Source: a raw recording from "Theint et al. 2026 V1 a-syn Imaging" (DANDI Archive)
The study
Lewy body dementias involve alpha-synuclein aggregates in cortical neurons and impaired visual perception. Thy1-jRGECO1a mice were injected in primary visual cortex (V1) with alpha-synuclein pre-formed fibrils, which seed aggregates, or a control solution, then imaged awake through a cranial window over the following months, to test how the pathology affects spontaneous and visually evoked activity.

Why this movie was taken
It is one of many recordings, here spontaneous activity before a black screen 4 months after injection; the file does not say which injection this mouse got. Two-photon imaging of upper-layer V1 in a head-fixed mouse. jRGECO1a, a red calcium indicator shown in grey, brightens in neurons and their processes when they fire; it does not report aggregates. Left: fluorescence. Right: rise above each pixel's 30th percentile, black 0% to white +60%, smoothed, dim pixels damped; faint flickering grain is photon noise. 150 frames, 0.4 s apart (four 10 Hz frames averaged), 0 to 59.6 s, an excerpt of a longer recording. Pixels 1.1 µm. Frames were rigidly aligned; motion in depth and bleaching remain. Averaging blurs fast events. The view may be rotated or mirrored. No stimulus times are given.

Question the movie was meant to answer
Which cells or processes in this field change in brightness without a visual stimulus, when, how often, and are they active together or separately?

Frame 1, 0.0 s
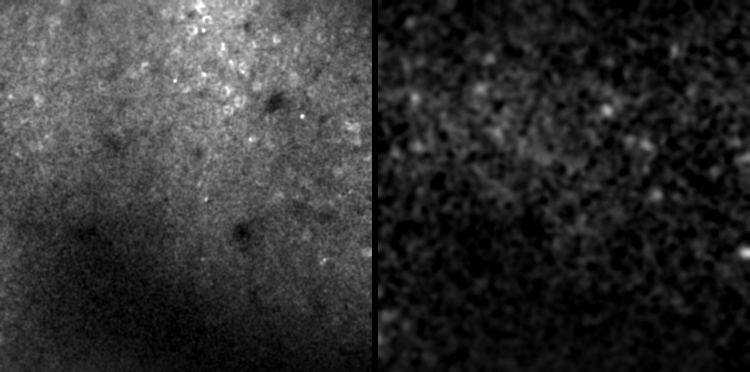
This field is upper-layer V1 in an awake mouse, where excitatory neurons expressing jRGECO1a under Thy1 sit in a dense felt of dendrites and axons. Spikes open voltage-gated calcium channels, calcium binds the indicator and it brightens, then fades as calcium is cleared; in V1 of anaesthetised Thy1-jRGECO1a mice the signal halves in only about 0.11 to 0.18 s after a visual response [PMC6181368], so one 0.4 s frame can hold a short burst and most of its decay. With only a black screen, activity must come from recurrent cortical, thalamic and arousal-related inputs. The recording probes which neurons fire spontaneously and whether they do so together; it cannot reveal aggregates, and the injection is unknown.

A loose cluster of cell bodies stands out as rings, because the indicator fills the cytoplasm and is largely excluded from the nucleus. The compact bright dots could be processes or indicator trapped in lysosomes, as reported in these mice [PMC6181368]; only fluctuation would tell. Dark round gaps are probably blood vessels, and the broad dim region may lie beneath a surface vessel or express poorly, so silence there means little.

The network now looks quiet. A few soma-sized or smaller spots are modestly above baseline, the strongest at the field's edge, and the neuropil between them is only faintly raised. The ringed cells show no shared rise, so any activity looks sparse, though one frame cannot separate weak transients from noise.

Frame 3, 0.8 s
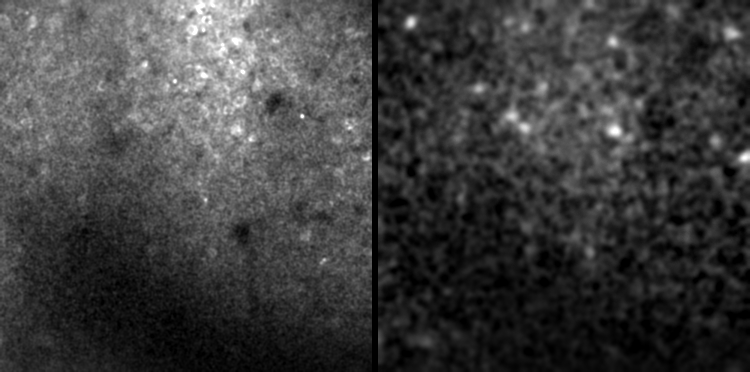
Individual neurons are firing brief bursts in quick succession rather than all together. At 0.4 s two adjacent ringed cells in the cluster brighten side by side; one was already slightly raised at 0.0 s. A separate soma further out and the cell at the opposite corner also rise. By 0.8 s the ringed pair and that separate soma have largely faded, while a neighbour just beyond the pair is now among the brightest. The corner cell stays raised, and one cell at the field's edge brightens as another there fades.

Rises this short fit one or a few spikes each, followed by calcium clearance. The adjacent pair may share input, but one coincidence could be chance. Neuropil around the cluster is also diffusely brighter at 0.8 s, probably calcium in many fine dendrites and axons as local input increases. A small depth shift could also contribute, since some rings and fine dots look weaker, so the cell-to-cell sequence remains tentative.

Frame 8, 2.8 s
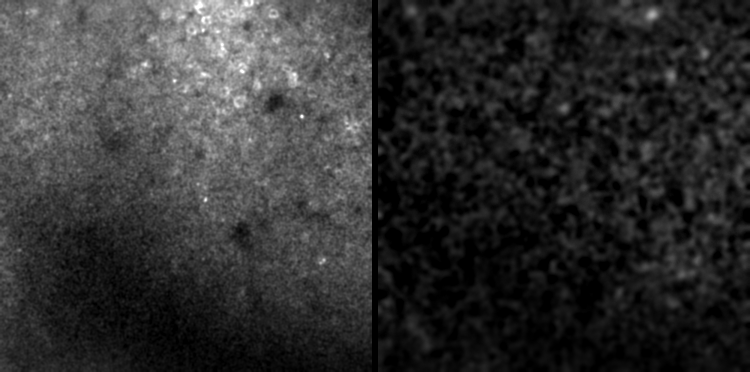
The burst of sparse firing winds down and the local network enters a lull. Most neurons active at 0.8 s, including the bright one at the cluster's lower margin, are back near baseline by 1.2 s; that cell's body also loses contrast in the raw fluorescence, so it stands out mainly when calcium is high. One soma modestly raised at 0.8 s peaks at 1.2 s and is gone by 1.6 s, showing that neurons fire staggered rather than together. Of two side-by-side somata lit at 0.8 s, one lingers faintly while its partner fades, perhaps after more spikes.

Few somata respond from 1.6 to 2.4 s, yet a weak, broad neuropil rise remains. By 2.8 s this haze drops, probably because shared synaptic input falls, though a depth change could contribute. Two somata near the cluster's far side then rise modestly. Several compact dots stay bright with no matching rise, favouring trapped indicator over active processes.

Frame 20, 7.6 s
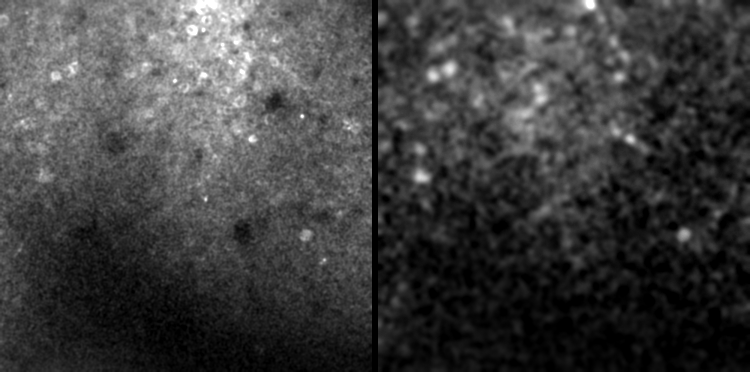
The network moves from separate single-cell bursts into a more shared active state. At 3.2 s a ringed neuron at the cluster's lower margin, its smaller neighbour and a separate flank cell begin to fire. The ringed neuron is strongest at 3.6 to 4.0 s, with a cell at the field's edge active at 3.6 s. It drops sharply by 4.4 s and is bright again at 5.2 s, so it bursts at least twice. By then most others are quiet. A neuron outside the cluster rises modestly at 4.4 s, fades, then climbs from 5.6 s to the strongest peak of this stretch at 6.0 s, showing independent timing.

After a lull at 6.8 s, neuropil over the cluster and its flank brightens from 7.2 s and strongly at 7.6 s, together with several scattered somata, including a side-by-side pair. This probably reflects a volley of recurrent or arousal-related input, with calcium rising in many fine processes while only some neurons spike. Thin streaks, one running from a small bright spot, may be dendrites carrying calcium signals, though a depth shift could add to both haze and streaks. The dim region stays uninformative.

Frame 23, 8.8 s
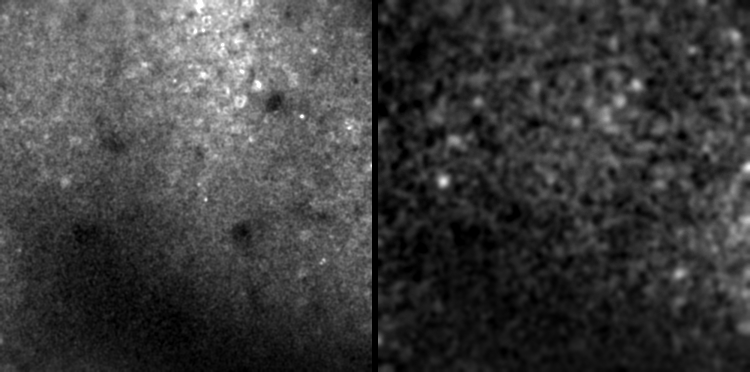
The shared active state breaks up into a staggered sequence of small groups. The side-by-side pair fades by 8.0 s as other somata nearer the cluster flare, mostly fading over the next two frames. A separate neuron at the cluster's outer flank starts at 8.0 s, peaks at 8.4 s and is still raised at 8.8 s, probably after several spikes. At 8.4 s cells beside the dark gap at the cluster's margin also fire. This fits recurrent input recruiting different neurons at slightly different times, though common input with unequal spike thresholds would look similar.

The small spot with a streak at 7.6 s turns out to be one of a close pair: it fades by 8.4 s while a second spot, at the other end of the streak, is brightest at 8.0 to 8.4 s and has dimmed by 8.8 s. Both are therefore active rather than trapped indicator, probably two small somata or one soma and a neighbouring process. By 8.8 s neuropil near the earlier pair has quieted, while a broad haze rises at the field's opposite edge, perhaps local synaptic drive. The pair's raw rings vanish within 0.4 s, which ordinary calcium clearance allows, though a depth shift may contribute to the turnover and haze.

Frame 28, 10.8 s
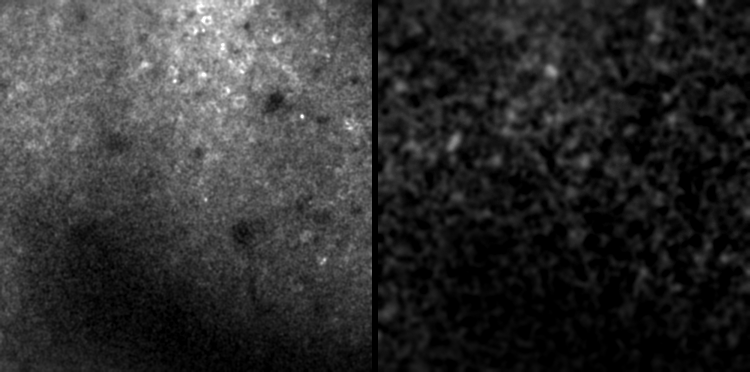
The local network passes through one last cluster of firing and drops into a lull. At 9.2 s the ringed neuron beside the dark gap peaks while the outer-flank neuron, raised since 8.0 s, is still bright; both are down by 9.6 s. By then several somata near the gap and farther toward the field's edge have risen within the same 0.4 s frame, most fading by 10.0 s. These neurons may share a brief input, though the averaging hides their firing order.

One small soma or process away from the cluster brightens at 9.2 s, dims at 9.6 s, brightens again at 10.0 s and is gone at 10.4 s, consistent with two short bursts. A flank neuron starts at 10.0 s, peaks at 10.4 s and is fading at 10.8 s, firing largely alone.

The edge haze and wider neuropil rise have collapsed by 10.8 s, probably as shared synaptic drive wanes. Many cluster rings stay sharp, so defocus alone is unlikely, but a small depth shift may contribute.

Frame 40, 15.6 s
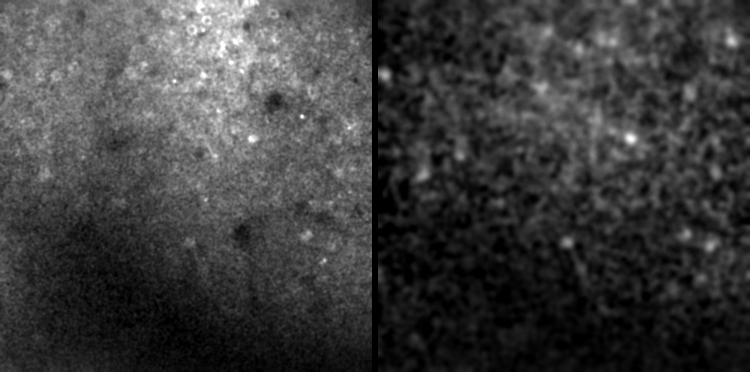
The network stays in its lull for about 4 s, broken by strong single-cell firing, then enters another shared active state. One ringed neuron at the cluster's flank brightens strongly almost alone at 11.2 to 11.6 s and is back near baseline by 12.4 s, probably after a short burst. At 13.6 s a neuron in the corner nearest that flank fires the strongest burst of this stretch, rising about 70%, with three or four somata weakly active at the same moment; it is mostly faded at 14.0 s. A small spot with a short tail at the cluster's margin flares at 14.0 s and is gone by 14.8 s, perhaps a soma or dendrite. Between these events neurons and neuropil stay near their lull level.

From 15.2 s a compact cell below the cluster brightens, and at 15.6 s it is still strongest, alongside scattered somata on both flanks and diffuse neuropil around the cluster. It sits at the spot that carried a streak at 7.6 s, so the same cell is probably recruited again. Another small spot farther down now shows a thin streak, perhaps its dendrite. A shared recurrent or arousal-related volley could explain the group, but flank rings also sharpen in the raw fluorescence, so a depth shift probably contributes; the compact cell's strong rise is the firmest sign of firing.

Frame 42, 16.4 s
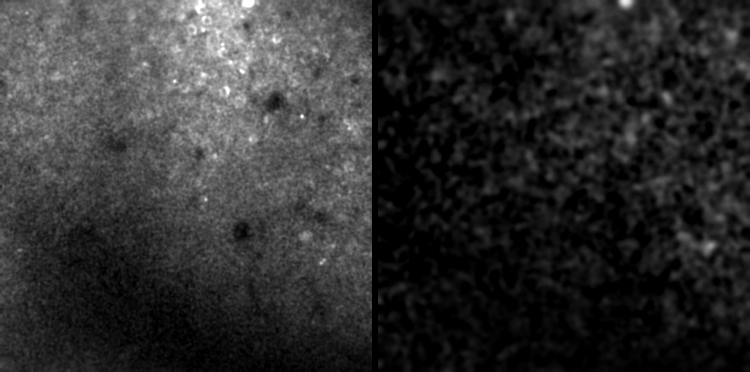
The shared active state collapses within 0.8 s, leaving single neurons firing on their own schedules. The scattered flank somata and the streaked process are already near baseline at 16.0 s, while the compact cell below the cluster stays bright and is nearly back to baseline by 16.4 s, so it probably fired more than one spike. A neuron on the flank near the dark gap rises only at 16.0 s and is mostly gone one frame later. A cell cut by the field's edge beside the cluster begins to rise at 16.0 s and is by far the brightest at 16.4 s, suggesting a burst that builds as its neighbours quieten.

Neuropil falls across the field, probably as shared synaptic drive wanes. Flank rings also vanish and the dark gaps look sharper while cluster rings persist, so a depth shift, perhaps tilted, likely exaggerates this fall; the lost flank signals are weak evidence of silence.

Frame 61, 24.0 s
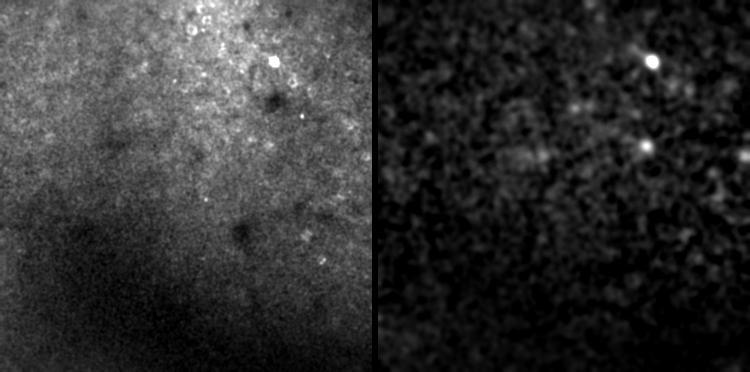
The network falls nearly silent and then returns to activity in changing groups, with a few strong single-cell bursts. The edge cell so bright at 16.4 s has largely faded by 17.6 s. At 18.4 s about ten somata rise at once, several around the dark gap, but many flank rings appear in the raw fluorescence in the same frame and stay until about 22.4 s, so tissue has shifted in depth and brought cells into focus. The compact cell below the cluster, up only in that one frame, is the safer sign of firing. At 18.8 s both somata and neuropil are close to baseline.

By 20.0 s a neuron in the far corner and one of two neighbouring ringed cells near the dark gap fire strongly, the ringed cell already climbing at 19.6 s, while neuropil rises beside the cluster. Its partner stays evenly raised from 18.4 to 21.2 s, which fits better focus more than spikes. At 21.6 s these have faded and the haze lies below the cluster, with several somata on the lower flank, so local input probably recruits different patches in turn.

At 22.8 s one cluster neuron fires intensely amid quiet neuropil, showing that strong bursts need no visible shared state. By 24.0 s it has faded and a soma above the dark gap dominates, with another bright one below it. Short streaks from both are probably dendrites carrying calcium.

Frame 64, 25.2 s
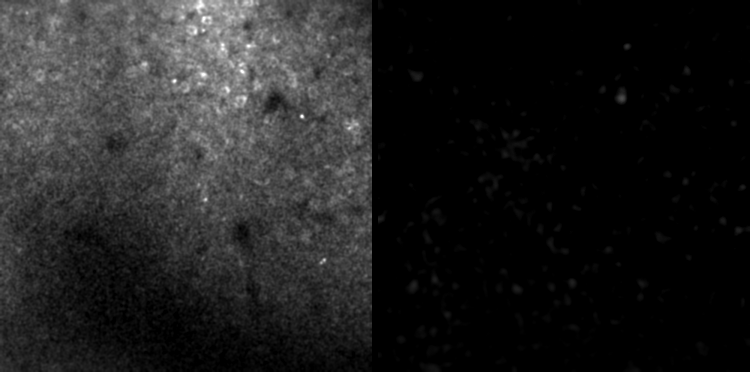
The network winds down from a few strong bursts, through a weak staggered phase, to near silence. The soma above the dark gap decays from 24.0 to 24.4 s, its dark nucleus reappearing as a ring, and is mostly gone by 24.8 s. The bright soma below the gap fades alongside it, as expected when calcium is cleared after a burst. A neuron beside the first soma rises only at 24.4 s and drops by 24.8 s, so neighbours again fire out of step. At 24.8 s several cluster somata are weakly raised, and at 25.2 s one faint cell remains.

The neuropil signal falls by about a tenth across the whole field between 24.8 and 25.2 s, the dim region included. The constant compact dots do not dim with it, so this is not a loss of illumination; calcium has probably dropped in dendrites and axons throughout the field as shared drive wanes. In other V1 recordings neuropil fluctuations are coherent over at least 200 µm [PMC5519560]. The burst soma's ring disappears as other cluster rings sharpen, so a small depth shift probably occurred too, making its final fade and those weak rises less certain as signs of spiking.

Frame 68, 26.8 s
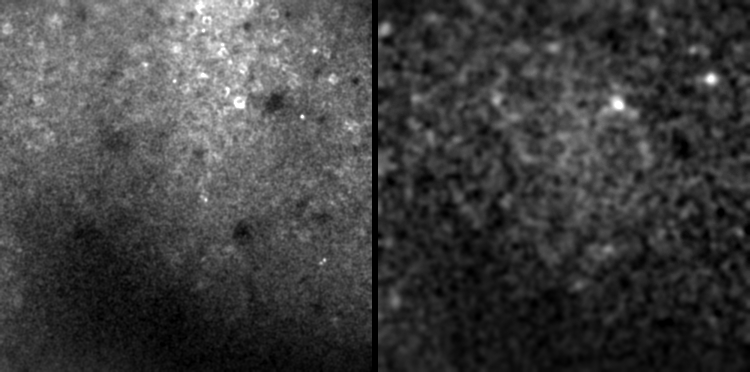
The network climbs out of its near-silence into a shared active state, with one cluster neuron leading into it and outlasting its neighbours. The ringed neuron beside the dark gap, the faint cell left at 25.2 s, stays weakly raised through 26.0 s and then climbs to a strong peak at 26.8 s, its raw ring brightening too. It probably fires a few spikes first and then a burst. Other cells join at different times: somata at the nearby field edge rise from 25.6 s, are clear at 26.0 s and fade by 26.4 s; several cluster neighbours and two lone somata below the cluster rise at 26.4 s, then mostly fade; a flank neuron flares only at 26.8 s.

Neuropil rises across the field from 26.0 s and is strongest around the cluster at 26.8 s, where it fades gradually into its surroundings. A centred patch like this, with compact dots that do not brighten, points to calcium in many fine processes, probably driven by growing recurrent or arousal-related input, rather than to a change in illumination. Far-flank rings sharpen by 26.8 s, so a small depth change may add to it; the two bright somata remain the firmest signs of single-cell firing.

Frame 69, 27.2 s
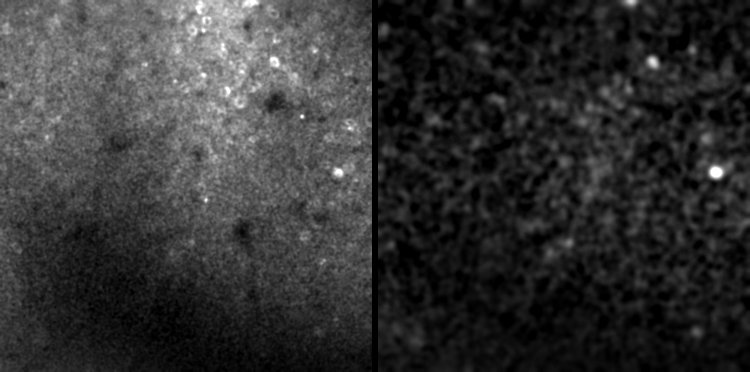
The active state passes to a different set of neurons as its shared component fades. The ringed neuron beside the dark gap, at its peak at 26.8 s, is near baseline by 27.2 s. Its ring is still visible, so it has not simply left focus; its burst probably ended early in the previous frame and calcium was then cleared. The flank neuron that flared with it has also faded.

Three other somata rise within the same 0.4 s: one above the dark gap, perhaps the cell that burst at 24.0 s, one cut by the field's edge near the cluster, and a compact flank neuron that is by far the strongest. These may share an input or fire together by chance.

Neuropil falls broadly but stays weakly raised below the cluster, suggesting that synaptic drive is waning and becoming more local. Far-flank rings disappear too, so a depth shift probably exaggerates the fall and may affect the flank cells' apparent turnover.

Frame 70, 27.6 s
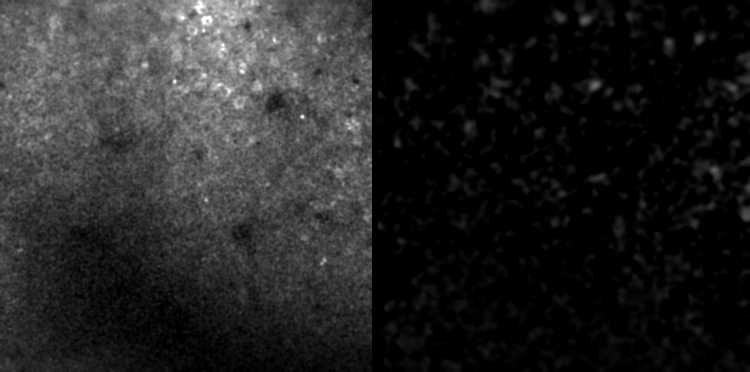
The shared active state gives way to a lull as the three neurons that flared at 27.2 s stop firing together. The compact flank neuron drops from by far the strongest signal to about a quarter of its rise at the same spot, while the soma above the dark gap and the cell cut by the field's edge return almost to baseline. Ordinary calcium clearance can do this: jRGECO1a in Thy1 mice halves in about 0.11 to 0.18 s after visual responses [PMC6181368], so a burst that ends during one 0.4 s frame leaves only a residue in the next. The largest response leaving the clearest residue fits that view.

Some tissue movement probably adds to it, since the soma above the gap loses its ring and a flank ring vanishes while some cluster rings persist. Neuropil falls across the field, even in the dim region, while compact constant dots do not dim, so illumination is not the cause; shared synaptic drive has probably waned. Only weak scattered patches remain, none a convincing new burst.

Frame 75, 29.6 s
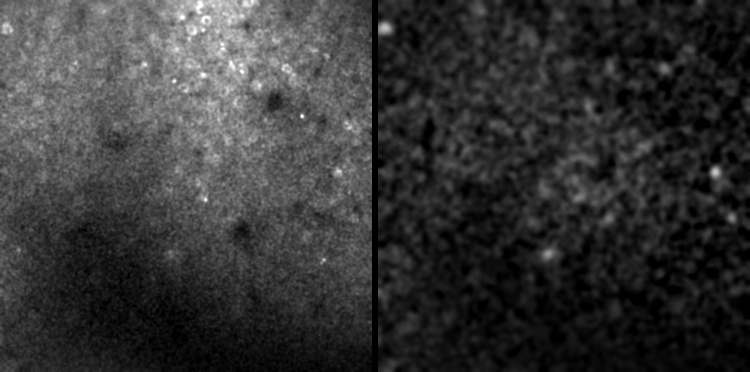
The network falls to near silence, then re-enters a shared active state over about 0.8 s. At 28.0 s almost no soma or neuropil is raised. At 28.4 s a pair of neighbouring somata beyond the dark gap rises weakly and stays faintly raised to 29.2 s, too weak to be called a strong burst. A far-flank soma flares at 28.8 to 29.2 s and a cluster neuron at 29.2 s, as neuropil brightens mainly on the far flank; both cells fade by 29.6 s.

By 29.6 s the haze covers most of the field, strongest below the cluster. A corner neuron with a clear raw ring, a compact flank neuron and a soma below the cluster rise together, while most cluster neurons stay quiet. Recurrent or arousal-related input probably drives calcium into many fine processes but pushes only some neurons to spike.

Texture away from the cluster softens, so a small depth change may contribute, but the compact constant dots do not brighten with the haze. A change of illumination is therefore unlikely, and the rise in the dim region too probably reflects input shared across the field. The three compact somata remain the firmest evidence of spiking.

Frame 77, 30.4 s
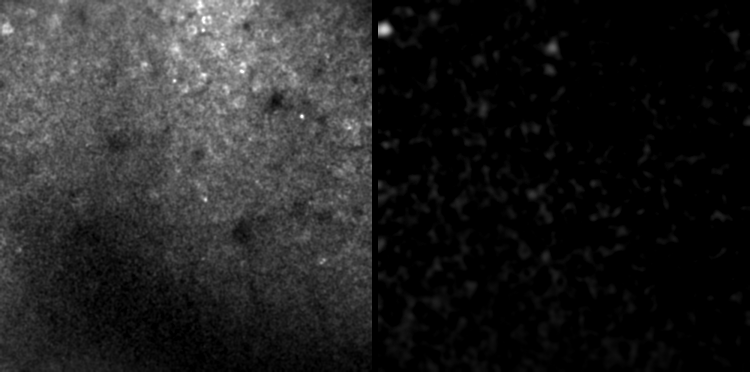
The shared active state collapses over about 0.8 s, while the corner neuron keeps firing or fires again. The compact flank neuron that flared at 29.6 s is already gone by 30.0 s, and the soma below the cluster leaves only a faint residue, probably because their bursts ended and calcium was being cleared. Neuropil stays raised below the cluster at 30.0 s, then drops across nearly the whole field by 30.4 s, as if shared synaptic drive outlasted those bursts and then failed.

The corner neuron dims at 30.0 s and is strongest at 30.4 s, suggesting a second burst that needs no visible neuropil rise. In the cluster, one soma is weakly raised at 30.0 s, and two different neighbours replace it at 30.4 s, again out of step.

A ring beside the dark gap vanishes at 30.4 s as the gap itself changes shape, so a depth shift probably exaggerates the neuropil fall and may affect the weak cluster signals.

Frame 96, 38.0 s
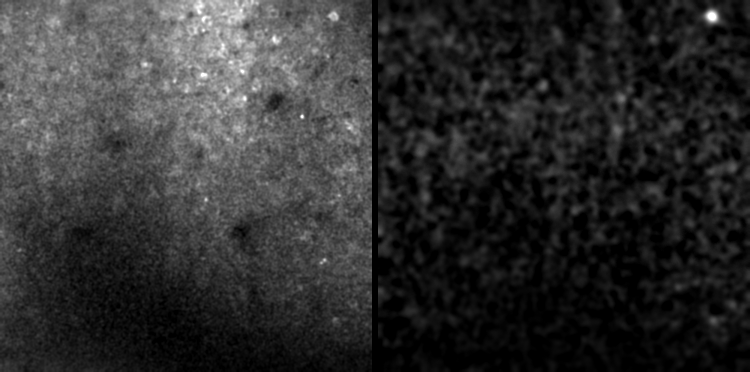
The network drifts through weak, scattered firing while its neuropil signal switches between low and raised every second or two, and strong bursts occur in either state. The corner neuron has mostly faded by 31.6 s, and at 32.8 s a soma above the dark gap fires clearly while haze rises on the far flank. By 33.6 to 34.0 s the field is almost completely silent. Weaker somata around the gap follow at 34.4 s, when neuropil has returned, and the ringed neuron beside it is moderately raised at 35.6 s after another brief fall.

At 36.8 s two far-flank neurons are bright in an almost silent field; one began at 36.4 s and the brighter one flares only at 36.8 s. The brighter has a short streak, probably a calcium-filled dendrite. They may share input, but one coincidence is weak evidence. Both are back near baseline by 38.0 s, when the opposite corner's neuron, the one that burst at 13.6 s, fires intensely again amid broad neuropil haze but few active somata.

Cluster rings stay sharp at 36.8 s, so defocus cannot explain the field-wide drop, and over these swings the constant dots do not follow the haze, so illumination is an unlikely cause. Widely shared synaptic or axonal calcium that comes and goes is the likelier reading.

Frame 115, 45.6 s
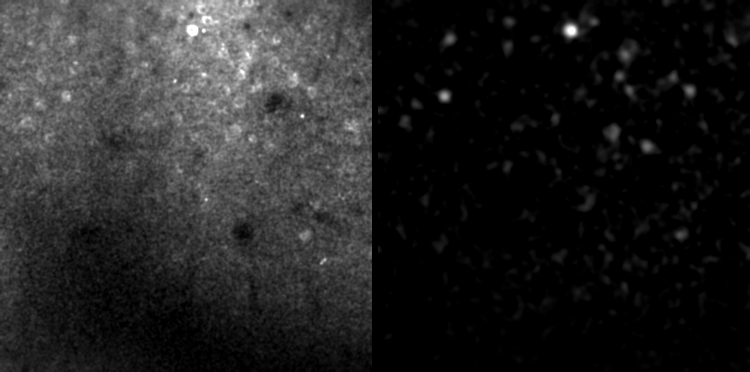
Individual neurons keep bursting in turn, with two brief moments when many cells rise together. The corner neuron is near baseline by 39.2 s, when a far-flank soma and a cell beside the cluster rise modestly. At 40.4 s the nearer of two somata above the dark gap becomes active, peaking at 40.8 s, and a soma just below the gap follows at 41.2 s. At 40.4 s the haze covers the far flank and falls away gradually over some tens of micrometres, so neuropil input there is probably regional.

At 42.4 s about a dozen somata, led by one beside the gap and the ringed neuron, rise within a single frame as neuropil brightens across the field, probably a shared volley. Most fade by 42.8 s, but the ringed neuron, its ring filling in, is strong again at 43.2 s before fading by 44.0 s.

Neuropil rises again at 44.8 s, and at 45.2 s well over a dozen somata are bright, a compact far-flank cell and a cluster neuron most of all. By 45.6 s the flank cell is fading while the cluster neuron is at its peak, its whole body filled, so it probably fired a dense burst. Flank rings sharpen together at 45.2 s, so a depth shift probably inflates this count; those two strong cells are the firmest evidence of firing.

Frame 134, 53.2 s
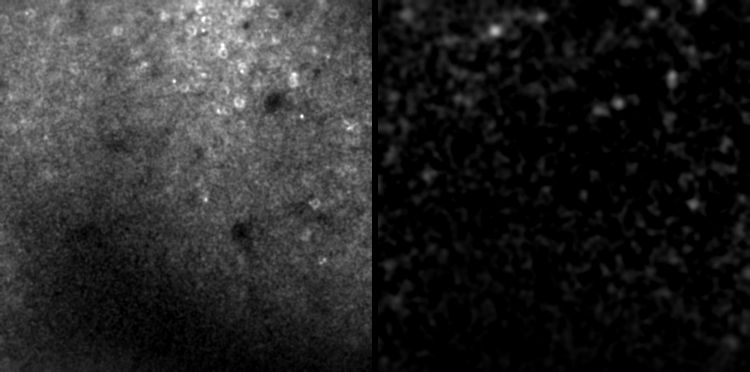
The network stays in sparse turnover, with a few neurons bursting repeatedly while most neighbours remain near baseline. The cluster neuron that dominated at 45.6 s dims at 46.0 s and brightens again at 46.4 s, probably a second burst; by 46.8 s its dark nucleus has reappeared as a ring, as expected once calcium is being cleared. At 47.6 s the ringed neuron beside the dark gap starts firing and at 48.0 s it is joined by two somata across the gap. It returns to near baseline at 48.8 s and is equally strong at 49.2 to 49.6 s, with one of the two across the gap up again at 49.2 s. This is a clear second burst, and the repeated pairing suggests that those two cells share input.

At 50.8 s a different soma just below the gap, weakly raised at 46.8 s, is strongest and the ringed neuron is near baseline. The ringed neuron is moderately raised again at 52.0 s and weakly at 53.2 s. Neighbours seem to alternate, but each fires so seldom that missing one another could be chance. At 52.4 s a far-flank soma gives the strongest signal, almost alone.

By 53.2 s only scattered weak rises remain, the clearest in a soma toward the field's edge. Neuropil stays low through most of this stretch, so these bursts need little widespread drive.

